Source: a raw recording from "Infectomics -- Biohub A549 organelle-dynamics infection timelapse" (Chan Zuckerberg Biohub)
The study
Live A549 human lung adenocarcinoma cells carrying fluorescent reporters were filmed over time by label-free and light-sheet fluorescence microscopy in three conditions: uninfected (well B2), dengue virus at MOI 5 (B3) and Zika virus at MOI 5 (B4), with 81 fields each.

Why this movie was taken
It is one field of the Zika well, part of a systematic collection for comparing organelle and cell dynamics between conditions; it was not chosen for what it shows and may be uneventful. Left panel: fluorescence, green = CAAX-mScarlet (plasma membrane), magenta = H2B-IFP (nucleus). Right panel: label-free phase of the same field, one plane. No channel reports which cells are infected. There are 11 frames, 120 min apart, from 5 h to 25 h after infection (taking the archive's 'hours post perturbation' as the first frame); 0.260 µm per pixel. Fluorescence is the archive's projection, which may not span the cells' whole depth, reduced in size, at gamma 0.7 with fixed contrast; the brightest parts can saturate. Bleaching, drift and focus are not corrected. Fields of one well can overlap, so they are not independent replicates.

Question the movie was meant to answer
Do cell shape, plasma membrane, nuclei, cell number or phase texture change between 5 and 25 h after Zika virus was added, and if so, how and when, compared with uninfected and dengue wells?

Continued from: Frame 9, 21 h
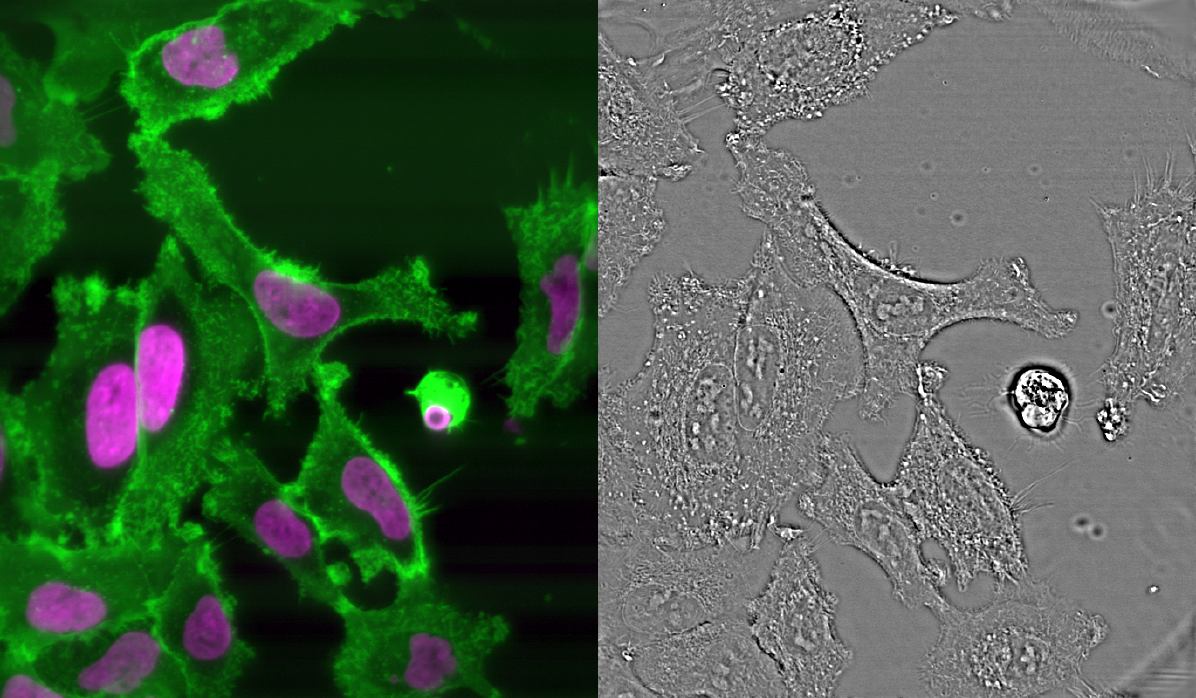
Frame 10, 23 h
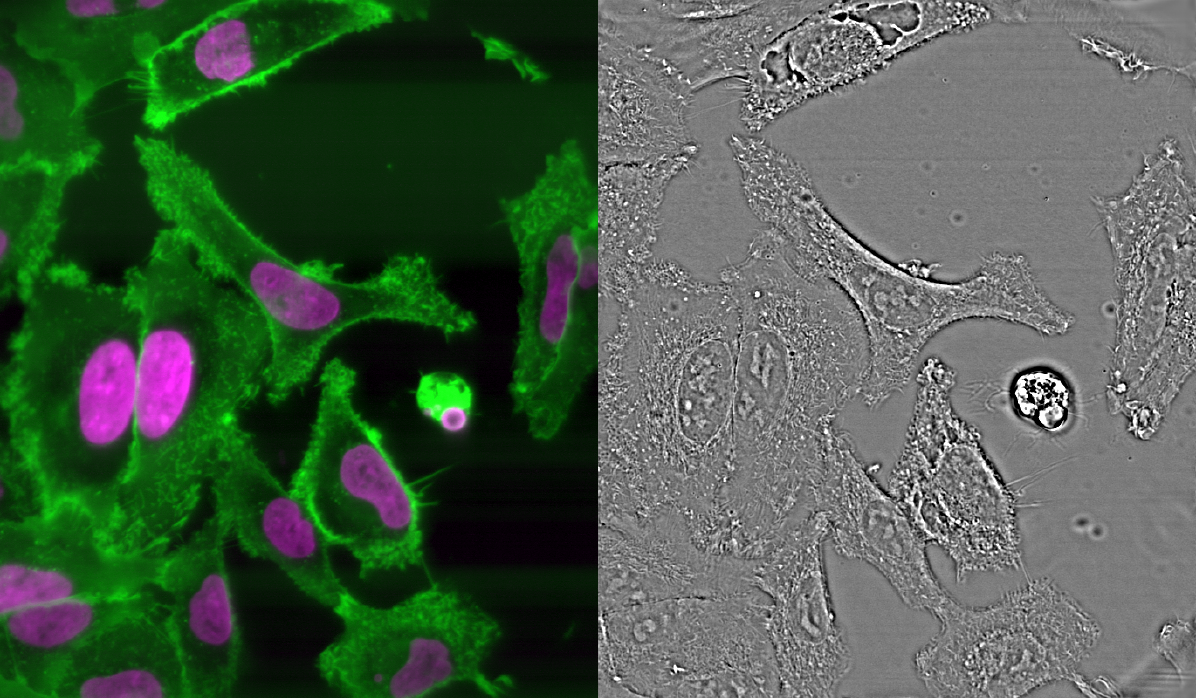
Two cells now form smooth-walled spaces beside their nuclei, so the change is already shared. In the uppermost cell, large irregular spaces have opened on both sides of the nucleus where there were granules at 21 h; the nuclear notch has gone, and the side facing the larger space is flattened, as if pressed. In the elongated cell, smaller smooth-bounded spaces lie along the concave side of a nucleus now indented by about 1.7 µm, within a coarser cytoplasm. Other studies describe ER-derived vacuoles in Zika-infected cells, sometimes ending in paraptosis-like death (PMC6971992). The lack of clear CAAX-mScarlet lining fits internal membranes better than fresh macropinosomes. This is the most suggestive infection-like change so far, but other ER or osmotic stress could cause it. Neither cell has fragmented chromatin and both remain attached, so neither has visibly died.

Elsewhere, the travelling cell has lost its contacts with the uppermost and elongated cells. The stable pair's nuclei have slid level and stay smooth. The apoptotic body persists with one H2B ring and two small H2B pieces beside it, supporting fragmentation of the second body. The vacuolation is thus confined to two cells, not field-wide.

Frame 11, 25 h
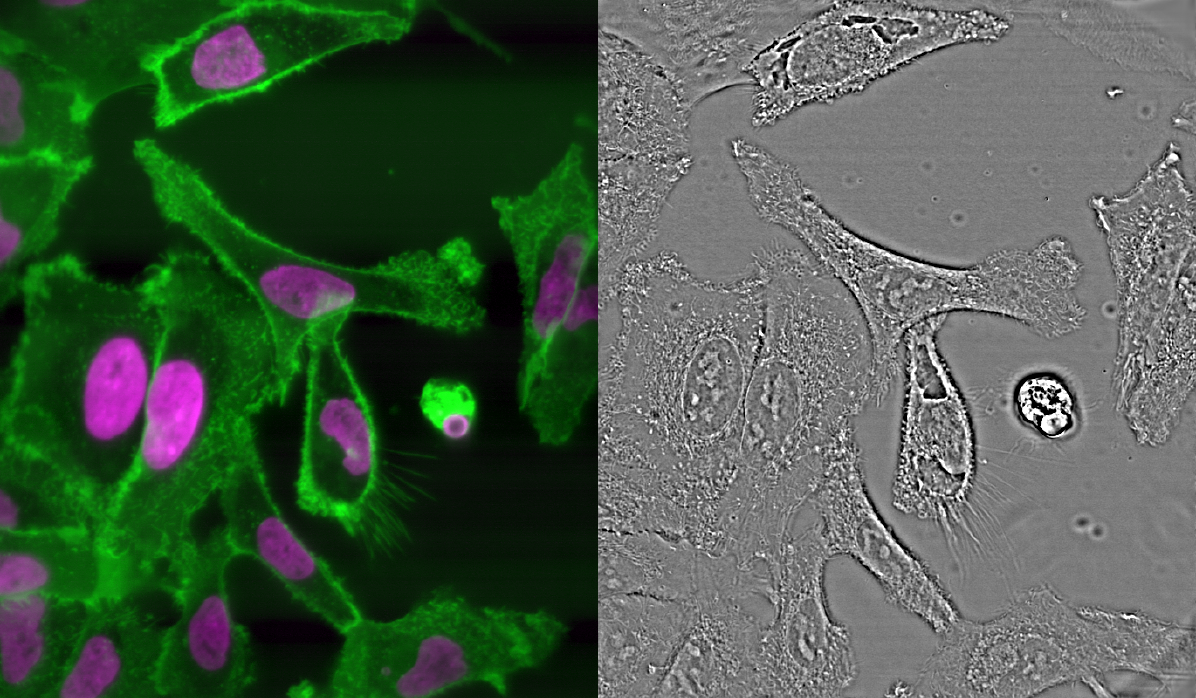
The elongated cell's vacuoles have enlarged and probably merged: the small spaces beside its nucleus at 23 h have given way to one large smooth-walled space above it and a smaller one below. Its nucleus is now notched by about 2 µm, probably pressed by the swelling compartment. CAAX-mScarlet is sparse in its interior, but no sparser than in several unvacuolated neighbours, so that is not a sign of vacuolation. Coarse texture preceded the spaces in both vacuolated cells, yet this cell was about as coarse when narrow at 5 h, so granularity alone is weak evidence of damage. ER-derived vacuolation fits known Zika effects, and in other A549 work virus output climbs from about 16 h (PMC8265652). Similar spaces occur at 23 to 25 h in another Zika field and not in three uninfected fields, which favours a link with infection without proving it.

Both cells remain attached with unfragmented chromatin. The uppermost cell's spaces have narrowed and its nucleus is rounder, so swelling may be partly reversible. The elongated cell still moves: it trails retraction fibres and its tip overlaps the travelling cell's nucleus. The stable pair's nuclei slide on, unvacuolated, and the apoptotic body persists. By 25 h the response is patchy: one death, two vacuolated cells, otherwise active neighbours.

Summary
A549 cells move by pushing out ruffles, gripping the substrate and contracting, while Zika, where it has entered, copies its RNA in ER-derived membranes that neither reporter marks. From 5 to 15 h the cells mainly migrated and swapped neighbours, leaving retraction fibres and tapered tails; one pair kept its shared border throughout. Tracked nuclei stayed intact, apart from passing indentations, the deepest (about 3 µm) at 13 h and gone by 15 h. At 17 h one cell, probably the former spindle, was blebbing with condensed H2B bodies. By 19 h it was a compact, vacuolated body with ring-like chromatin, consistent with apoptosis, and it persisted to 25 h as one of its two H2B bodies broke up. A lower-left cell probably divided between 17 and 19 h, although no metaphase or anaphase was caught. Late on, two cells developed indented nuclei and coarse cytoplasm, then smooth-walled perinuclear spaces. Both had spaces by 23 h, large in the uppermost cell and small in the elongated one; by 25 h the first set had narrowed and the second had enlarged. Both cells stayed attached with unfragmented chromatin, and their neighbours kept moving.

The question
The movie answers this partly. Shape changed throughout, but as ordinary migration (5–15 h). The late changes are confined to a few cells: one apoptotic death (17–25 h), and two cells with deformed nuclei (from 19 h and 21 h) and vacuoles (23–25 h). Most other nuclei stayed smooth. Sparse interior CAAX-mScarlet and granular phase texture also occur in cells without vacuoles, so they do not identify the change. Cell number shows no clear trend, because cells crossed the field edges, one died and one probably divided. In the comparison fields, similar smooth spaces appeared at 23–25 h in a second Zika field, which also held several blebbing corpses; they were absent from three uninfected fields at 19–25 h, which held almost no corpses. The one dengue field had many corpses by 25 h and a finely vesiculated cell, but no clear large smooth spaces. Vacuolation therefore tracks the Zika well in this small sample and fits Zika's known ER effects. Infection is unmarked, the uninfected fields were more crowded, and fields of one well are not independent, so blinded scoring of all fields is still needed.

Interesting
First, the nucleus was indented before large spaces appeared: from 19 h in the uppermost cell, about 4 h earlier, and from 21 h in the elongated cell, about 2 h before small spaces and 4 h before large ones. In other work Zika replication vesicles gather on one side of the nucleus in A549 cells (PMC13288479), so a growing compartment could press there first. I am moderately sure of the order, but not of the organelle or of a viral cause. Test with an ER-lumen reporter, frames every few minutes and staining for Zika NS3 or double-stranded RNA afterwards.

Second, notch depth alone does not separate these cells: the deepest notch, at 13 h, reverted within 2 h, whereas the two late indentations lasted at least 2 h and led into vacuolation. Migration and swelling may deform nuclei by different routes. This is tentative, since nuclear orientation also matters. Test with three-dimensional nuclear imaging, lamin and centrosome markers, and myosin inhibition.

Third, swelling may be reversible: the uppermost cell's spaces narrowed within 2 h as its nucleus rounded, and a vacuolated cell in the second Zika field also had smaller spaces at 25 h than at 23 h. This is against inevitable rapid collapse, though focus and shape changes could contribute. Test by following vacuole volume and survival of each cell beyond 25 h.

